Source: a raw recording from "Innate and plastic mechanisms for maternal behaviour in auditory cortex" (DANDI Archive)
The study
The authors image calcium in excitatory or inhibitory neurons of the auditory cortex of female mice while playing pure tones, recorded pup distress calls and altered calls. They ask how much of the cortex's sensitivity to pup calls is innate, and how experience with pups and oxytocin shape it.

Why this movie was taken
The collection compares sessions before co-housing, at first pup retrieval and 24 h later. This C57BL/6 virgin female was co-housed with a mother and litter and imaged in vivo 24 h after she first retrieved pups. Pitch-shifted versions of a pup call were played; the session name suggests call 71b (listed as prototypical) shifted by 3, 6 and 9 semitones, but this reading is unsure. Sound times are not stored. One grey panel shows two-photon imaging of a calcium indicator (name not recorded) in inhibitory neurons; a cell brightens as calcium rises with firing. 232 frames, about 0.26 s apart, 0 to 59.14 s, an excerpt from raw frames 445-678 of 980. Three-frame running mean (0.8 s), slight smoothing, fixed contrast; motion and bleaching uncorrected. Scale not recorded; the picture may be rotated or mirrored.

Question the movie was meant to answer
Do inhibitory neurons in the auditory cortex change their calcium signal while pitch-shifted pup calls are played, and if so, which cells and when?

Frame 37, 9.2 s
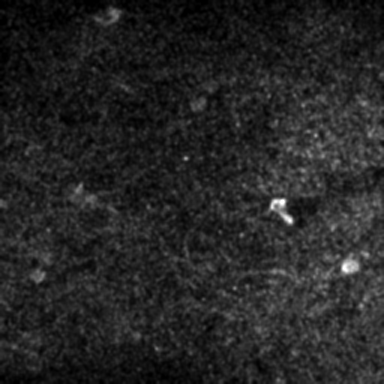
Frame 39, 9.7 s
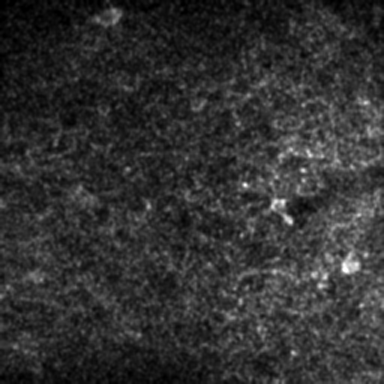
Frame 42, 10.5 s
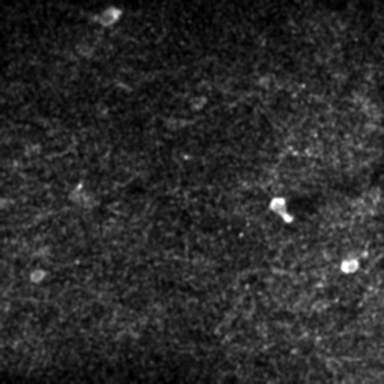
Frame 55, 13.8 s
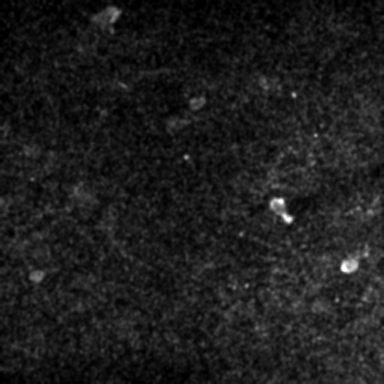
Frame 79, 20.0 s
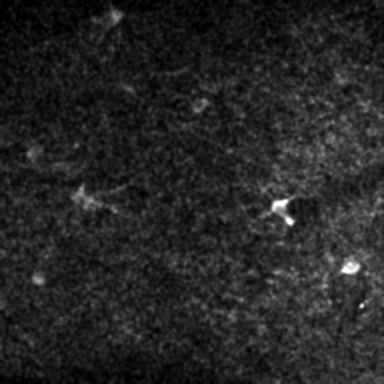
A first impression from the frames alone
Two classes of neurite: an early mesh and late branches that follow the somata. Seen: the mesh and curved fibre peak at 9.7-10.0, 40.5 and 50.9 s and fade within a second. The multipolar neuron's short process (10.5, 41.2, 51.7 s), its long straight branch (41.7-42.2, 51.7-52.2 s) and the beaded neurite beside the lobed cell (41.7-42.2, 51.7-52.2 s) instead appear in the later, somatic phase. Known: thin processes generally load and clear calcium faster than somata. Inference: if thinness alone explained the neuropil lead, these thin branches should lead too. Their lateness favours an early mesh made largely of axons from other cells, perhaps outside the plane, with local somata and dendrites driven later.

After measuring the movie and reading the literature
A few local branches light after the mesh
In this patch of mouse auditory cortex a web of inhibitory-cell fibres brightens first, and the branches of one visible neuron usually brighten about a second later, but these late branches are a few hand-picked examples and not a proven second class of fibre.

The reader saw a fine mesh flash first and a few branches light later with the cell bodies, and proposed two classes of neurite, the early one made largely of axons from other cells.

First what failed. When segments are picked only by how much they vary, 32 of 95 are repeatedly early and none is repeatedly late; other settings agree. The late class is a handful of hand-chosen processes. The same classifier misses those weak processes in most events, so this limits the claim without disproving the examples. Axonal identity, depth and cell type could not be tested, and sound times are not stored.

The examples hold in 6 of 7 named sightings. The multipolar neuron's short process is dark at the mesh peak in 3 of 3 large events and bright three to five frames later; its long branch does so in the 2 named. The beaded neurite by the lobed cell does so in 1 of 2. The lag is 0.8-1.0 s after undoing the running mean, which is symmetric and cannot create it. The late rise survives regression on motion and focus proxies, although movement is not fully excluded: at 20 s, during a 1.5 px jump, the multipolar process rose with the mesh.

The strongest evidence is a tone recording of the same field. The mesh flashed five times; the multipolar process followed, late, in two and gave no response within about two seconds in three. The mesh is therefore not mainly this neuron's arbor. That is shown for one neuron in one mouse.

The link to somata is weaker than I first wrote. The multipolar process and branch follow their own soma best in both movies, but other somata come close, and outside the events one is higher with tones. The branch near (205,265) is not specific to its cell in the main movie, and the beaded neurite follows no soma there and is early in one tone event. Late elements share a common drive, perhaps sound offset, arousal or movement.

Timing also changes with the event: the fibre at y~270 leads in 3 of 3 large call events, fires alone at 13 s, and is early in 0 of 5 tone events. Early and late describe responses, not fixed kinds of neurite.

The nearest paper opened is PMC6226614, where SST axons in auditory cortex peak before the later NDNF interneuron activity; PMC6338468 attributes a neuropil lead to unseen cells. Left as new is seeing both, with neurites resolved, in one field. The source paper could not be opened. I rate this a modest new case of a known kind.

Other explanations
1. No second class; a few local cells respond late, and any neurite may be early or late by event: about 0.5, favoured by 0 late against 32 early unselected segments, and by the y~270 fibre, early in 3 of 3 large call events and in 0 of 5 tone events. It is compatible with the mesh coming from other cells.
2. Early rise of the branches masked by the mesh: about 0.05 for the multipolar process (9/0/-4 units at mesh peak against late maxima 67/56/54, null SD 5-7). Open for the beaded neurite at 10 and 41 s (null SD 10-12).
3. Depth or lateral motion: about 0.15. The late rise survives regression on five constant spots and xy shift (process 2.6/1.9/2.7, branch 0.6/4.0/2.6 robust SDs; the branch does not stand out at 10 s). Against: there is no structural channel, the spots vary by several z, and the multipolar soma brightens with movement at tone f153-154 and at 20 s. Movement or arousal could drive the shared late signal.
4. Sound-offset or late-call response: about 0.35, overlapping with the main account; untestable without sound times.
5. Thin before thick in one population: about 0.1 as the whole account; thin branches that lag by 3-4 frames oppose it.
6. Processing: the 3-frame mean is symmetric and cannot create a 3-4 frame lag, but it blurs onsets by one frame and can hide a sub-frame early rise. The single plane mixes depths, so out-of-focus somata could contribute to the mesh. The excerpt (234 of 980 frames) gives only three large events plus one smaller. The fixed contrast clips the brightest somata, not the neurites.

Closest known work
PMC6226614 (opened), nearest: two-photon imaging in mouse auditory cortex layer 1. SST-interneuron axon calcium peaks after sound onset at the local minimum of NDNF interneuron somata, whose responses continue after SST activity has largely decayed. Same: inhibitory processes early, other local interneurons active later. Differs: labelled classes imaged separately, an initial fast NDNF excitation, noise bursts, no neurites compared with their own soma. What is left as new: mesh and the processes of a visible neuron resolved in one frame series, and the dissociation in 3 of 5 tone events.
PMC6338468 (opened): striatal cholinergic neuropil rises up to 2 s before the somatic event and decays faster, attributed to arbors of unseen cells of the same type. Same inference; differs in region, one-photon endoscope and a mainly dendritic account.
PMC4460767 (opened): A1 VIP cells spike about 7.5-10.6 ms later, far short of 1 s.
PMC13725235 (opened in part): cortical offset responses, relevant to rival 4.
PMC5519560 (opened, no timing passage found): V1 neuropil more reliable than somata (abstract).

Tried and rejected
A late class by unselected segmentation: none found (0 late of 95), with the stated limit that the classifier misses the weak hand-drawn late processes. A fixed early identity for mesh fibres: rejected by the y~270 fibre. The beaded neurite as a branch of the lobed cell: not supported (r 0.18, p 0.09 here; -0.30 with tones). The branch near (205,265) as that cell's own: not specific here. A somatic dip of the lobed cell during the mesh (175 to 137 at 10 s): no comparable dip at tone events 17, 97 or 197 and confounded with movement at f153-155. Effects of co-housing: not testable.

